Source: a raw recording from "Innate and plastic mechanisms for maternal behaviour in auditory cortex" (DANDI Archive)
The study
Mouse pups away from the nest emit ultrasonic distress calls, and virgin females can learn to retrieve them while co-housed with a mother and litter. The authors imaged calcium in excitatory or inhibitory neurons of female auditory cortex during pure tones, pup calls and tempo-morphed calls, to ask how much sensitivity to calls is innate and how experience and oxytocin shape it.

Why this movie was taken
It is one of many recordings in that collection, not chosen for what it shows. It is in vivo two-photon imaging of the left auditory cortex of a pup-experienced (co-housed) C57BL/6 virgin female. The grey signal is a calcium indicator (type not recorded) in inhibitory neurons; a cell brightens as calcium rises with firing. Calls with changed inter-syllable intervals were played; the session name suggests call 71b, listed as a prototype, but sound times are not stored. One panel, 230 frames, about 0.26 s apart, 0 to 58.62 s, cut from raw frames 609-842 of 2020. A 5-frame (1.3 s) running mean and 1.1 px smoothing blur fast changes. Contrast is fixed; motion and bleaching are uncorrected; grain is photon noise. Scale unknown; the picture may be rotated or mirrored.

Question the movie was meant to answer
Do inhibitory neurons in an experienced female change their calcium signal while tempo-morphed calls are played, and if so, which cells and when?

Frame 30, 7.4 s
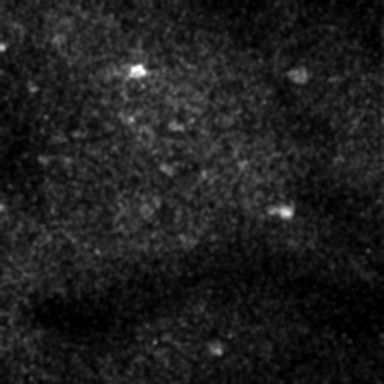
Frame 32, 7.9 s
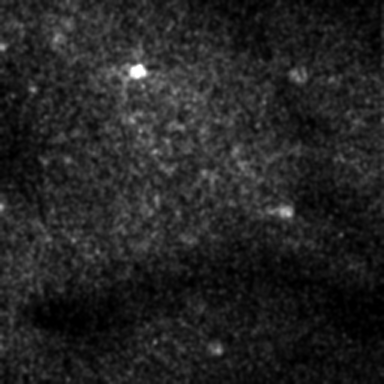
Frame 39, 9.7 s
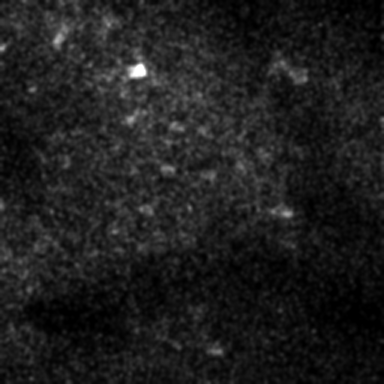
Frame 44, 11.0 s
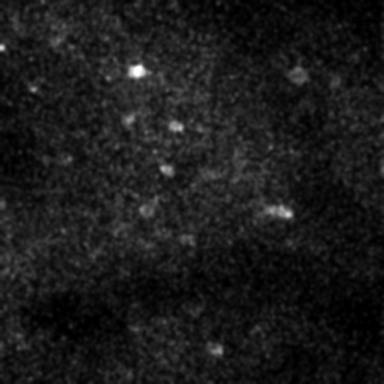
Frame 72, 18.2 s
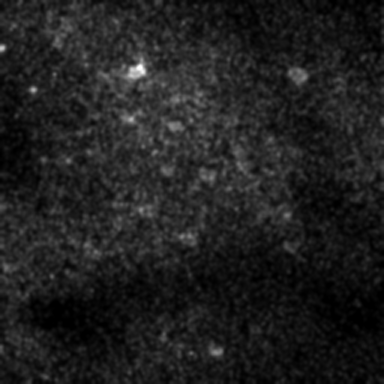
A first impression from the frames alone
A shared calcium rise recurs on a nearly fixed ten-second cycle. Seen: the haze and the brightest neuron rise together from about 7.4, 17.4, 27.5, 38.1, 48.1 and 58.4 s, while the round cell near the vessel shadow and the lone cell show no clear matching rise. Established: spontaneous cortical and arousal fluctuations are usually irregular, so steady spacing near 40 frames points to an external trigger. Inference: each rise is a trial-locked response, probably to a call, carried mostly by dendrites, axons and a few somata. Sound-evoked movement or arousal could produce the same pattern.

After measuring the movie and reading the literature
Inhibitory haze brightens at every ten-second trial
In 18 of 20 ten-second cycles, counted over four recordings from two experienced mice, the glow between inhibitory auditory-cortex neurons brightened at the same point of the cycle, as expected if it follows repeated sounds whose times were not stored; two further mice did not show it.

What cannot be tested comes first: the files hold no sound times, no silent trials and no body video. Sound as the cause, and fine processes as the source, therefore remain inferences.

What is seen is solid for this recording. The diffuse light between inhibitory cell bodies rises in 5 of 5 complete ten-second cycles, by 17-43%, with a sixth rise cut off by the clip's end. A 40-frame period beats every other from 25 to 60, and 71% of the field rises in all five cycles, against 1% when the test is shifted by half a cycle. The 1.3 s running mean did not create this: smoothed noise passed the fold test in only 2.3% of runs.

The rises fall near multiples of 40 raw frames. The same holds in both other recordings of this mouse (4/5 and 5/5 cycles) and in one of three other mice (4/5): 18 of 20 cycles in four movies from two animals. The same-mouse agreement is strong (p = 0.003); the agreement in the second mouse alone is only modest (p = 0.047), its best-fitting period was 41, and it has off-grid peaks nearly as large. Recording lengths fit 20 frames plus 50, 30 or 20 trials of 40, so I infer one stimulus per 10.24 s.

Two mice speak against a general claim: 1 of 5 and 0 of 5 cycles. Dimness is not the excuse, because an injected rise of 0.04-0.06 would have been found. The claim covers EV44 and EV31 only.

Cells differ. After background correction 6 of 16 rise, 3 fall and 7 do neither. Only two rise in all five cycles. The background is thus more dependable than most visible somata, but averaging and out-of-focus cells could explain that.

Optical causes are unlikely: the vessel shadow barely changes and the map is patchy. Lateral brain shift does not predict amplitude over 20 cycles. Even so, a large shift off the grid came with a haze rise in recording 592, and sounds are known to trigger small movements, so arousal may contribute.

This is mostly ordinary. The source abstract already concerns inhibitory call responses, though the paper could not be opened. The nearest opened paper reports pooled call responses in the same cortex of co-housed virgins. What remains is practical: the missing trial clock can probably be read from the haze.

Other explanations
1. Sound-triggered movement or arousal. For: haze rises with large off-grid shifts in 592 (raw 504) and after a shift in main (raw 735); sounds trigger small movements in mice. Against as sole cause: amplitude does not follow image shift over 20 cycles; shift speed at trial phase is not raised in main, 595 or 592, though slightly so in EV31 (0.212 vs 0.191) and EV104 (0.251 vs 0.156). Whisking or pupil change is invisible here. About 15% as main driver.
2. Non-sound trial cue (speaker click, hardware noise). No silent trials; not testable. About 5%.
3. Spontaneous rhythm near 0.1 Hz. Against: shared phase with the recording clock. About 4%; for EV31 alone the test is only p = 0.047.
4. Instrument cycle, gain or light leak. Against: patchy map, 3 of 16 somata fall, vessel barely changes; not in EV104 or NV41. About 2%.
5. Motion or focus artefact. Against: persists after registration and in cycles with under 1 px shift: 2/2 main, 3/3 in 592, 4/4 in EV31 and 4/5 in 595 exceed 0.03. Axial shift not measurable. About 2%.

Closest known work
Nearest opened: PMC8387235 (opened in part). Same: pooled calcium signal responding to pup calls in left auditory cortex of co-housed virgin females. Differs: fibre photometry with a pan-neuronal (Syn) GCaMP6s, no image, not inhibitory-only. Left as new: only that the pooled background of inhibitory-labelled tissue follows the trial clock in two mice.
PMC13321355 (opened in part): introduction says mothers and experienced virgins have pup-call-evoked, time-locked activity in left A1; own data are c-Fos maps.
PMC13326863 (opened in part): two-photon of excitatory auditory-cortex cells; tones trigger whisking. Bears on movement rival.
PMC9905016 (opened in part): sound-evoked V1 activity predicted by movements. Bears on movement rival; different area.
PMC7677212 (source; could not be opened). PMC4460767 (VIP neurons in V1 and A1; seen in search, a check, not opened).

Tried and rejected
- Averaging or excerpting as the cause: autocorrelated noise passed through the same 5-frame mean gave 2.3% false positives at p < 0.05, so the running mean does not create the cycle. It does widen rises and blur onset by about 2 frames. The excerpt limits each movie to five full cycles. Single-plane imaging mixes depths, so it could turn deep somata into haze.
- Dimness as the reason for absence in EV104 and NV41 (claimed in my first draft): withdrawn. Injecting the main-movie waveform at 0.04-0.06 dF/F would have been detected in both. Responses like main's are absent there; expression, depth, site or session could explain it.
- Wrong in my first draft: I listed too few locked cells and called the upper-right cell unlocked; counts are now 6 up, 3 down, 7 inside, of 16.
- Uniform gain, light leak and lateral motion: rejected.
- Tempo condition against amplitude: not run; trial order unknown.
- Full 2020-frame fold: not possible, raw file not supplied.

